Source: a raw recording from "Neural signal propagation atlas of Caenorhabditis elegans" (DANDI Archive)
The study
The authors stimulate single head neurons of immobilized, awake C. elegans one at a time with a cell-sized two-photon spot, usually about every 30 s, while imaging calcium across the head, to measure how activity propagates and compare this with anatomical wiring.

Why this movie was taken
It is one excerpt of many recordings collected to build the atlas, not chosen for its content. Worm 42 is an L4 with wild-type background (AML462), expressing nuclear GCaMP6s (brighter = more calcium) and the light-activated actuator GUR-3/PRDX-2 throughout its neurons. Left: fluorescence. Right: dF/F against the first 8 s, orange up, blue down, saturating at ±100%, each frame averaged with the previous one. A ring marks the aim from 3 s before a pulse, red during it. Pulses: RIH, 7.5-8.0 s (71% from left, 36% from top of each panel); an unidentified neuron, 38.3-38.8 s (68%, 30%). The clip runs 0-59.01 s, 119 frames, 2 volumes/s. Each frame is a maximum projection of about 25 planes, so depth is lost and nuclei overlap. Motion and bleaching are uncorrected: movement gives paired orange and blue edges, and a flash only during a pulse may be artefact. The dF/F baseline includes the first pulse. Scale not recorded; view may be rotated or mirrored.

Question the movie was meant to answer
Does calcium change in the targeted neuron or in other neurons around each pulse, and if so where, when and in which direction?

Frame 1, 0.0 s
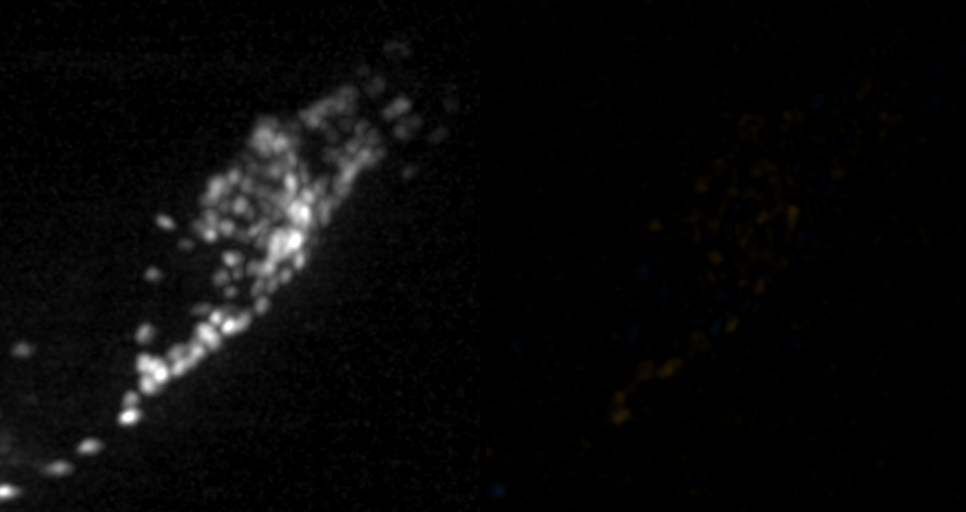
This is the head nervous system of an awake, immobilized worm. Each bright spot is a neuronal nucleus, and GCaMP6s inside it reports slow calcium changes that follow the cell's electrical activity. The dense mass is the head ganglia, whose neurites meet in the unlabelled nerve ring. The tapering file of nuclei is probably the retrovesicular ganglion leading into the ventral nerve cord, which would put the nose at the opposite end.

In C. elegans, most neurons studied signal with graded potentials through chemical synapses, gap junctions and neuropeptides. RIH, a single unpaired interneuron, is known to link mechanosensory neurons electrically and to contain serotonin. The pulse at 7.5 s should open the GUR-3/PRDX-2 pathway in RIH and depolarize it, testing whether calcium rises there and whether partners are excited or inhibited.

For now the network is unstimulated, with no strong activity in any cell. Nuclei differ greatly in brightness, which may reflect reporter expression as much as calcium. dF/F is only faintly positive in scattered ganglion and cord nuclei, with a few weakly negative patches. Slightly higher signal before bleaching, small movements or mild spontaneous activity could explain this, and one frame cannot separate them.

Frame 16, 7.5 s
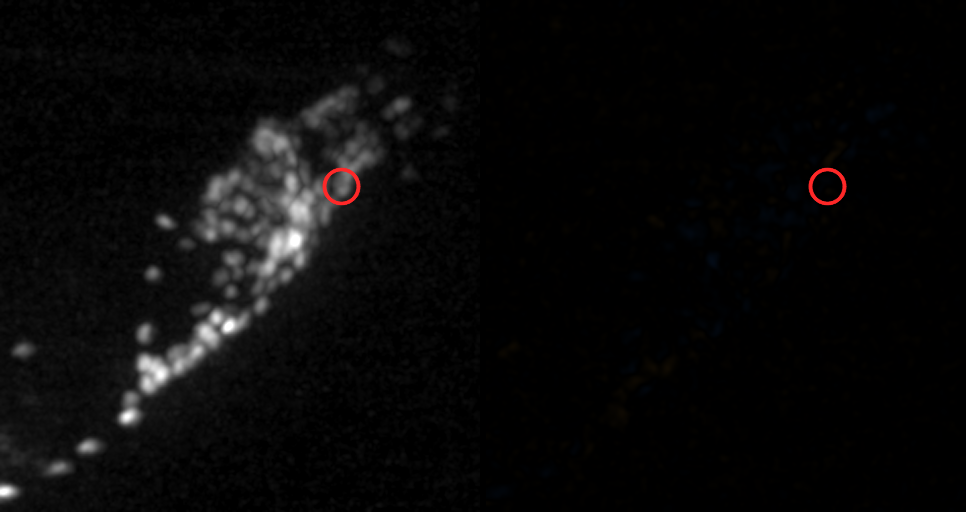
The light pulse has just reached RIH, but no calcium response is visible yet in it or in any other neuron. The nucleus inside the aim ring is dim, and its dF/F stays near zero. This doesn't show that RIH failed to respond. In other work, GUR-3 with the peroxiredoxin PRDX-2 responds to light or hydrogen peroxide (PMC9521893). That signal must depolarize the cell and raise calcium, which then has to reach GCaMP6s in the nucleus, so a delay of a second or more is plausible. Averaging with the pre-pulse volume would also halve an abrupt rise.

The network is not entirely quiet beforehand. Two isolated nuclei deep in the ganglia have lost roughly a fifth of their fluorescence since about 2 s while overall brightness held steady, so their calcium is probably falling after earlier activity. A few nuclei toward the nose creep upward. Both trends began without stimulation and can't be answers to RIH. The other weak patches, shared and quickly reversing, look like small movement or imaging flicker.

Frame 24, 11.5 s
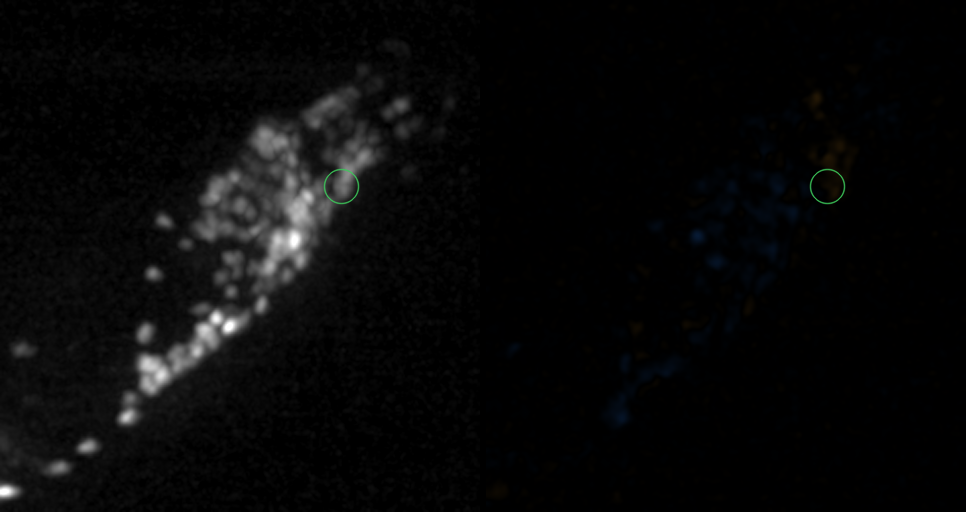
RIH shows a small calcium rise after its pulse, and it comes before any strong change in its neighbours. A flash in RIH at 8.0 s lasts one volume, so it is probably laser artefact. From about 9 s, however, RIH holds some 20 to 30% above its earlier level. Targets in other recordings of this study also rise only two to five seconds after their pulse, so a slow start fits GUR-3/PRDX-2 signalling.

A few nuclei on the nose side of RIH, probably in the anterior ganglion, are also up by 9 to 10 s, but these were already creeping upward before the light. A brighter nucleus at the ring's nose-side edge begins to rise only from about 10.5 s. OLQ and CEP neurons are known gap-junction partners of RIH (PMC3145979), so electrical spread is possible, though no nucleus here is identified.

At 11.5 s nearly the whole head dims for one volume without shifting sideways, which points to a change in depth or illumination rather than widespread inhibition. The two isolated nuclei farther back keep fading, continuing a fall that began before the pulse.

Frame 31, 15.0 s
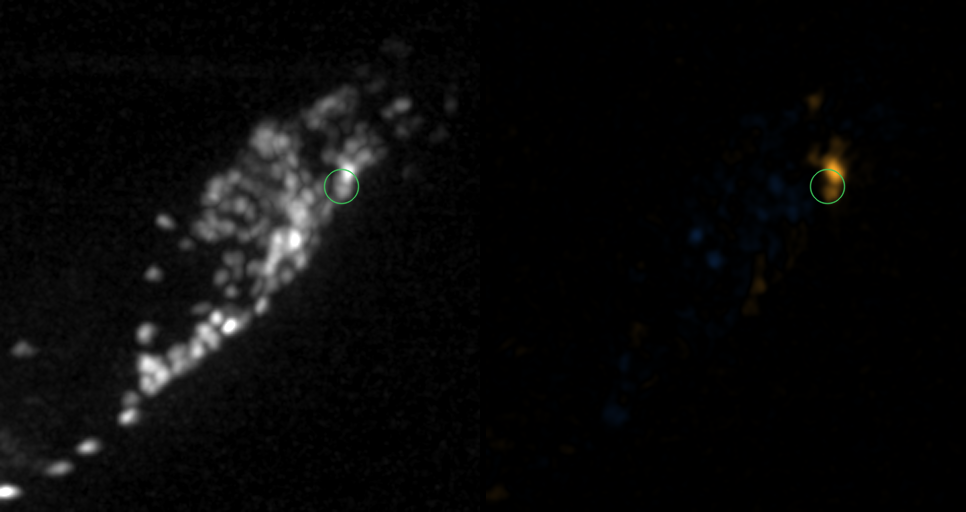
Calcium is now clearly rising in a small cluster at and just nose-side of RIH, 4 to 7 seconds after the light ended. The signal inside the aim ring strengthens from 12 s and has nearly doubled by 15 s. The nucleus at the ring's nose-side edge started later than RIH but climbs fastest after 12 s and is now plainly brighter in fluorescence too. These sustained gains have no matching loss beside them, so movement is an unlikely cause.

The brightest nucleus could be RIH itself, slightly off the aim, or a neighbour overlapping in projection. Lingering hydrogen peroxide or slow GUR-3 signalling could keep depolarizing RIH, with gap junctions probably recruiting neighbours. One trial can't exclude spontaneous activity.

The strong response is local, but a nucleus farther back along the probable ventral edge begins a weak gain at about 14 s, the first hint of a distant one. The retrovesicular dimming mostly eases by 13 s. The two isolated nuclei are now about 30% down; their fall predates the pulse and far exceeds the head's overall loss, so neither RIH nor bleaching explains it.

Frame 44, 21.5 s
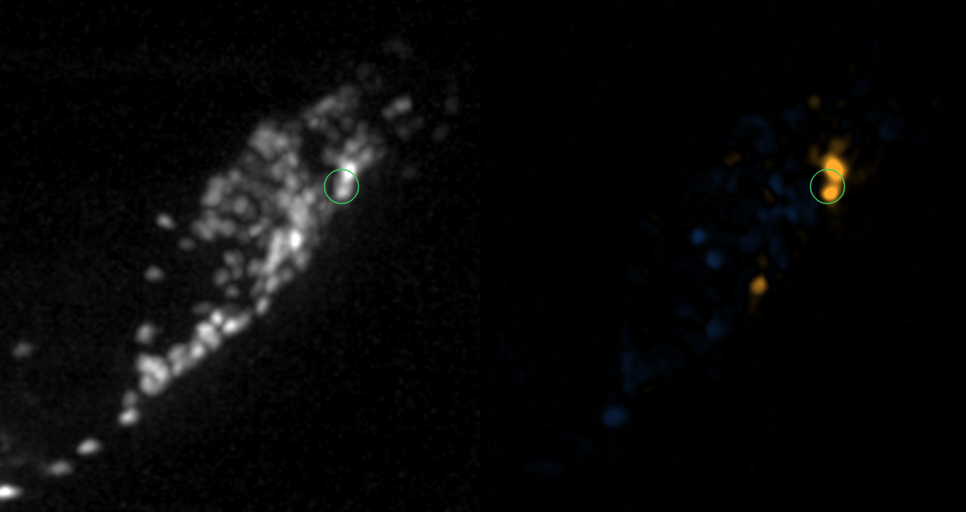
RIH and its nose-side neighbour now hold calcium high together, long after the light ended, so the activity is sustaining itself or its drive persists. The nucleus inside the aim ring, most likely RIH, steps between 16.0 and 16.5 s from about twice to nearly three times its starting level and resolves as a separate cell, so the strong signal at the ring's edge probably belonged to a neighbour. Both stay near the top of the dF/F range, and the neighbour's core saturates in fluorescence, which could hide further rise.

RIH's small early gain preceded the neighbour's, so spread from RIH is possible. The neighbour then grew far faster and may have helped drive RIH's abrupt step. Direct activation of the neighbour by stray light or peroxide, or a shared input, remains equally possible.

The third nucleus, farther back along the probable ventral edge, has strengthened since about 14 s and is distinctly active by 18 s. It is the first candidate distant response, though spontaneous activity remains possible. The two isolated nuclei keep falling at the same gradual pace, with no break after the pulse that would suggest inhibition.

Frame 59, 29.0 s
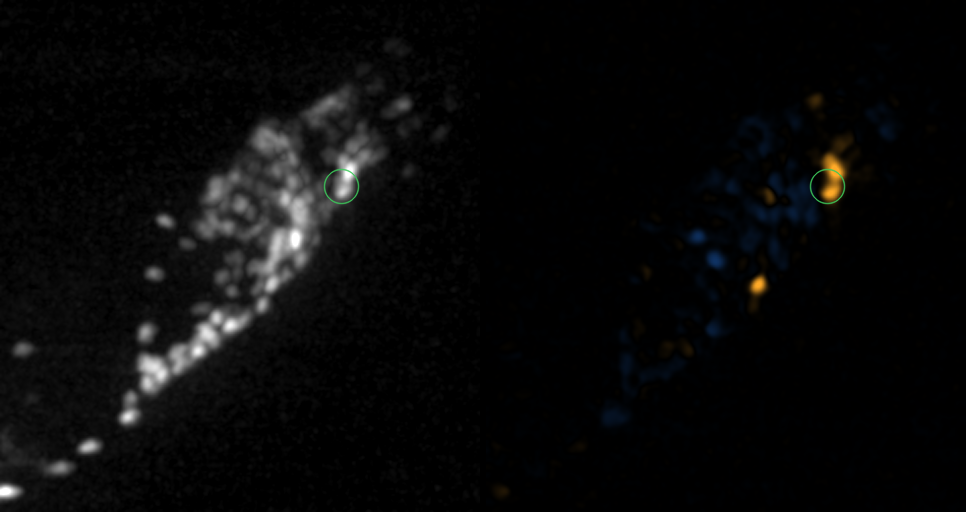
The active pair near the aim is starting to wind down, while the third neuron, farther back along the probable ventral edge, has reached its highest calcium. The nose-side neighbour, which had shown the faster strong rise, is also the first to ease, slipping below its plateau from about 27 s. The probable RIH nucleus stays high and weakens only slightly. Falling drive, or calcium clearance outpacing entry, could explain this, with bleaching adding a little.

The third nucleus strengthens from 21.5 s to about 26.5 s, then roughly holds. Because it climbs while the pair merely plateaus, it doesn't simply copy them. It may integrate their prolonged output through slow synaptic or peptide signalling, or be spontaneously active.

The two isolated nuclei have now lost nearly 60% of their starting signal, while the head as a whole has lost about 8%. That is far beyond bleaching and is probably a real calcium decline, or a slow depth shift of those cells, begun before the RIH pulse. Behind RIH, a group of overlapping nuclei shows gains beside losses, which looks more like local tissue displacement than inhibition.

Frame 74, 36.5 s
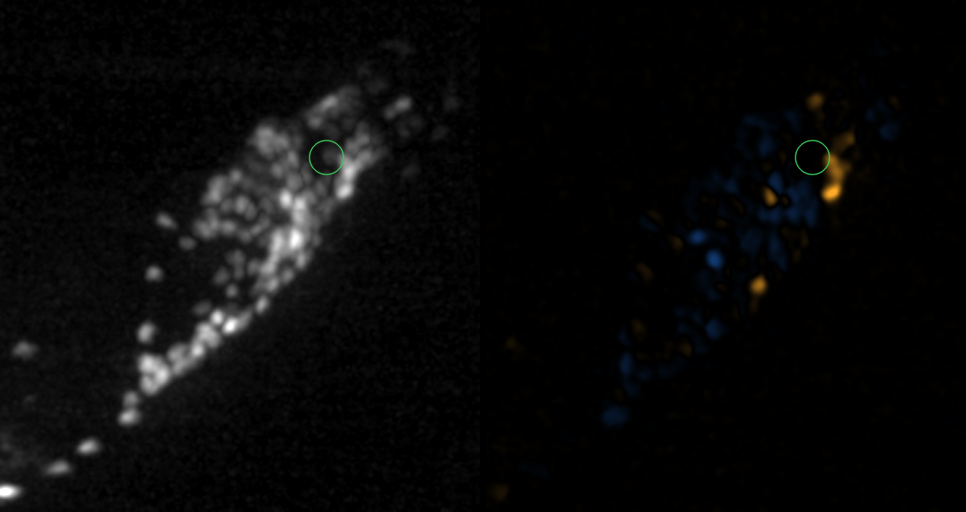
The response that followed the RIH pulse is subsiding at a different rate in each cell, while another nucleus toward the nose becomes active before the second stimulus. The nose-side neighbour has lost about half of its gain by 36.5 s, while the probable RIH nucleus stays close to its plateau. RIH therefore no longer needs the neighbour at full activity. Slow decay may be RIH's own property: its touch-evoked transients outlast those of its sensory partners, some by lasting 25 s (PMC3145979).

A nucleus farther toward the nose has risen gradually since about 27 s and has nearly doubled by 36.5 s. It could be a very late effect of the first pulse, but so long a delay makes spontaneous activity at least as likely.

The third neuron has stopped gaining. Its dip at 31.5 s coincides with a dip across the head, but it is lower again by 36.5 s, consistent with waning input or a spontaneous event ending. The two isolated nuclei have levelled off about 60% down, so their decline is ending rather than restarting.

The aim has moved to the next, unidentified neuron, which is dim with dF/F near zero. Because the still-active neighbour lies near the ring's edge, its decline could mask or mimic a small response there.

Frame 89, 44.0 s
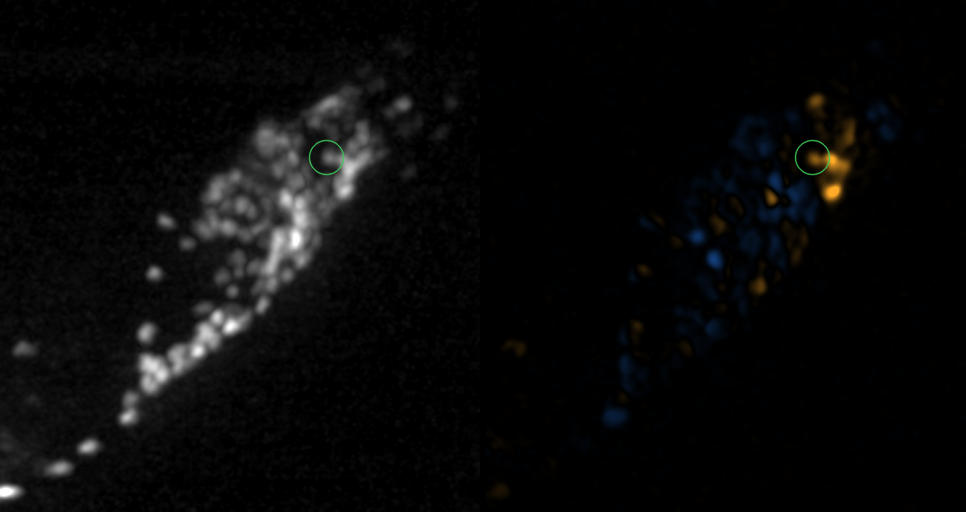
The newly stimulated neuron is now gaining calcium, and nuclei close to it have brightened first. The faint signal in the target at 39.0 s is probably leftover light artefact, but from about 41 s a rise is distinct, and by 44 s the target has become a separate bright spot at roughly three times its starting level. Growing for seconds after the light ends fits slow GUR-3/PRDX-2 signalling, as around RIH.

The first neighbour stops declining and barely rises. The quicker gains, at 39 to 40 s, are in a spot between it and the target and in a nucleus on its far side. Direct activation by stray light or peroxide is therefore at least as likely as synaptic or electrical spread, and overlap could inflate the target's signal. Another nucleus toward the nose turns on together with the target from 41 s and has nearly doubled by 44 s. Probable RIH dips at 43 s, when the whole head dims for a volume, so a new response there isn't established.

The third neuron keeps fading. Because it was already waning, this isn't good evidence for inhibition by the pulse. The two isolated nuclei stay low without a new drop. No neuron far behind the aim is convincingly recruited yet.

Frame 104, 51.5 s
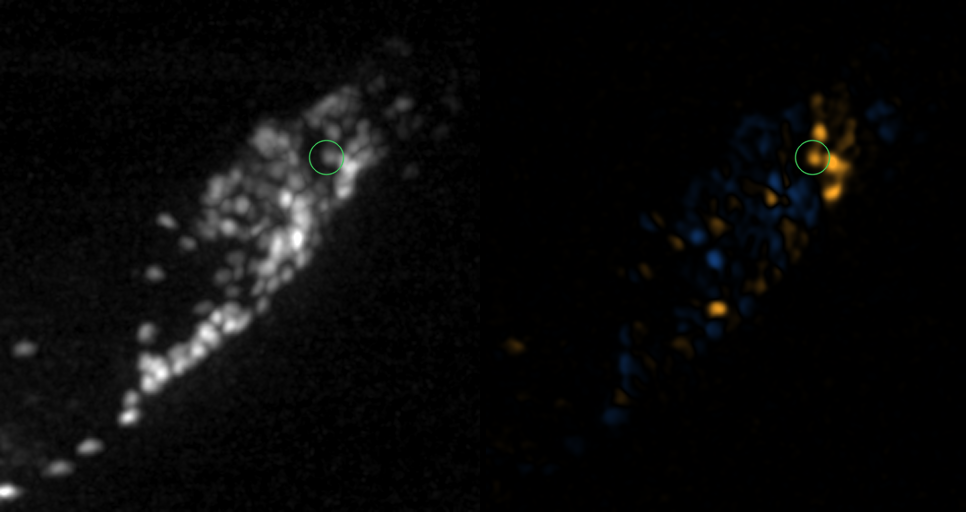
The second target's own response reaches a plateau, and one more distant neuron becomes active while the earlier third neuron drops out. Calcium in the target climbs until about 46 s, more than 7 s after the light ended, then fluctuates around a high level. A small nucleus next to it, toward the nose, jumps at about 46 s and keeps growing through 51.5 s. The first neighbour holds steady, probable RIH stays high, and the nose-side nucleus that turned on with the target remains active. The local group is again sustained together, through persistent peroxide or GUR-3 signalling, mutual coupling, or both.

Near the front of the probable retrovesicular file, a nucleus distinct from the third neuron starts rising around 45 s and climbs to about three times its starting level. A delay of 6 to 7 s would suit slow synaptic or peptide drive, but one trial can't exclude spontaneous activity. Its neighbour was already dim and doesn't deepen to match, so movement alone is unlikely, though small shifts there may contribute.

The third neuron keeps only about a quarter of its peak gain, continuing its earlier decline. The two isolated nuclei are unchanged, giving no new sign of inhibition.

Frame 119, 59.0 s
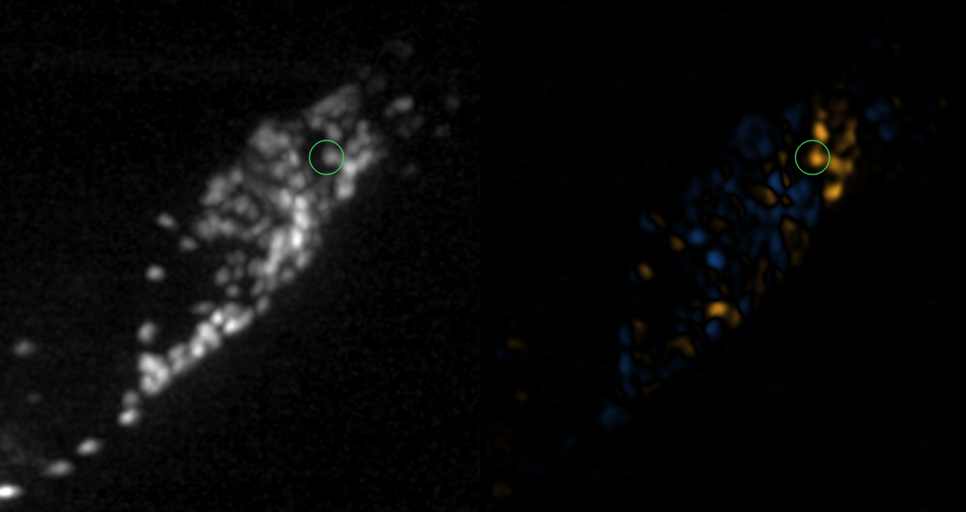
The second target keeps its calcium high 20 s after its light pulse, while the first neighbour winds down, so the local group is separating again. The target and the small nose-side nucleus fluctuate but stay strong through 59 s. The neighbour falls to a moderate level by 56.5 s, and probable RIH eases less, repeating their earlier order. Because the target holds as the neighbour fades, its signal isn't just overlap, as I had feared. It probably has its own lasting GUR-3/PRDX-2 drive or slower calcium clearance.

The distant nucleus near the front of the retrovesicular file stays strong to 56.5 s, then weakens by 58 s and partly recovers. The target dips too and a nucleus beside the distant one turns faintly positive, so movement or focus probably contributes.

The two dim nuclei don't change. Each pulse was therefore followed by slow, mainly local excitation. Distant recruitment is only tentative with one trial per target, and inhibition isn't established.

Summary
Head neurons convert light into depolarization through GUR-3/PRDX-2, and nuclear GCaMP6s follows the resulting calcium slowly. Known synapses, gap junctions and peptides can then pass activity on.

Before RIH's pulse (7.5-8.0 s) most of the network was quiet, but two isolated nuclei were already losing signal. RIH gained 20 to 30% from about 9 s. A nose-side neighbour began at about 10.5 s, rose faster and was strong by 13-15 s, and the probable RIH nucleus stepped up at 16.5 s. Both stayed high past 21.5 s. A third neuron, farther back along the probable ventral edge, rose from about 14 s, peaked near 26.5 s and kept about a quarter of that gain at 51.5 s. The neighbour waned before RIH. Another nucleus toward the nose rose from about 27 s, before the second pulse.

After the second pulse (38.3-38.8 s), spots beside the target strengthened by 39-40 s while the first neighbour merely stopped declining. The target and a further nose-side nucleus rose from about 41 s. From about 45-46 s, a small adjacent nucleus and one near the front of the probable retrovesicular file also became active. At 59 s the target remained high, while the neighbour had declined.

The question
Partly. Calcium rises at both targets, seconds after each pulse: probable RIH weakly from 9 s and strongly from 16.5 s (still high at 29.0 s), and the second target from about 41 s (44.0 and 59.0 s). Nearby neurons also rise, in several cases before the target's strong increase, so direct activation by stray light or peroxide competes with propagation. Overlap leaves RIH's identity uncertain. Two distant increases, the third neuron (14-36 s; 29.0 s) and the retrovesicular-file nucleus (45-59 s; 59.0 s), are candidate responses, but one trial per target can't exclude spontaneous activity. The largest decreases, about 60% in two isolated nuclei, far exceed the head's overall loss of about 10%, but they began before the first pulse and had levelled off by the second. They are not evidence of inhibition by either target. Paired gains and losses behind RIH look like local displacement.

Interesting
1. Calcium outlasts each half-second pulse by 20 s or more, and the neighbour decays before probable RIH. This could mean lingering peroxide, slow GUR-3 signalling, recurrent excitation, or RIH's own slow decay: its touch-evoked transients can last 25 s (PMC3145979). I am confident of the persistence, not the cause. Repeating the pulses in animals lacking the actuator, in *unc-13* or innexin mutants, and with a faster cytoplasmic sensor would help separate these.

2. Neurons beside the aim respond as fast as, or faster than, the target. RIH's weak gain came first, but its neighbour overtook it before RIH's step; after the second pulse, adjacent spots led the target by 1 to 2 s. They could be more light-sensitive, receive stray light, or share an input. The order is moderately secure, given overlap. Identifying them with NeuroPAL, aiming slightly off target and stimulating each alone would test this.

3. Some of the largest changes are not locked to a pulse. Two nuclei fall by about 60% from before the first pulse, a nose-side nucleus turns on about 19 s after it, and the third neuron wanes before the retrovesicular-file nucleus rises. They may belong to slow spontaneous network states or, for the gains, be late responses. I am confident of the timing of the decline, less of its cause, since slow depth shifts could contribute. Long unstimulated recordings with a calcium-independent marker would show whether such changes arise spontaneously, and randomized repeated pulses whether any is time-locked.

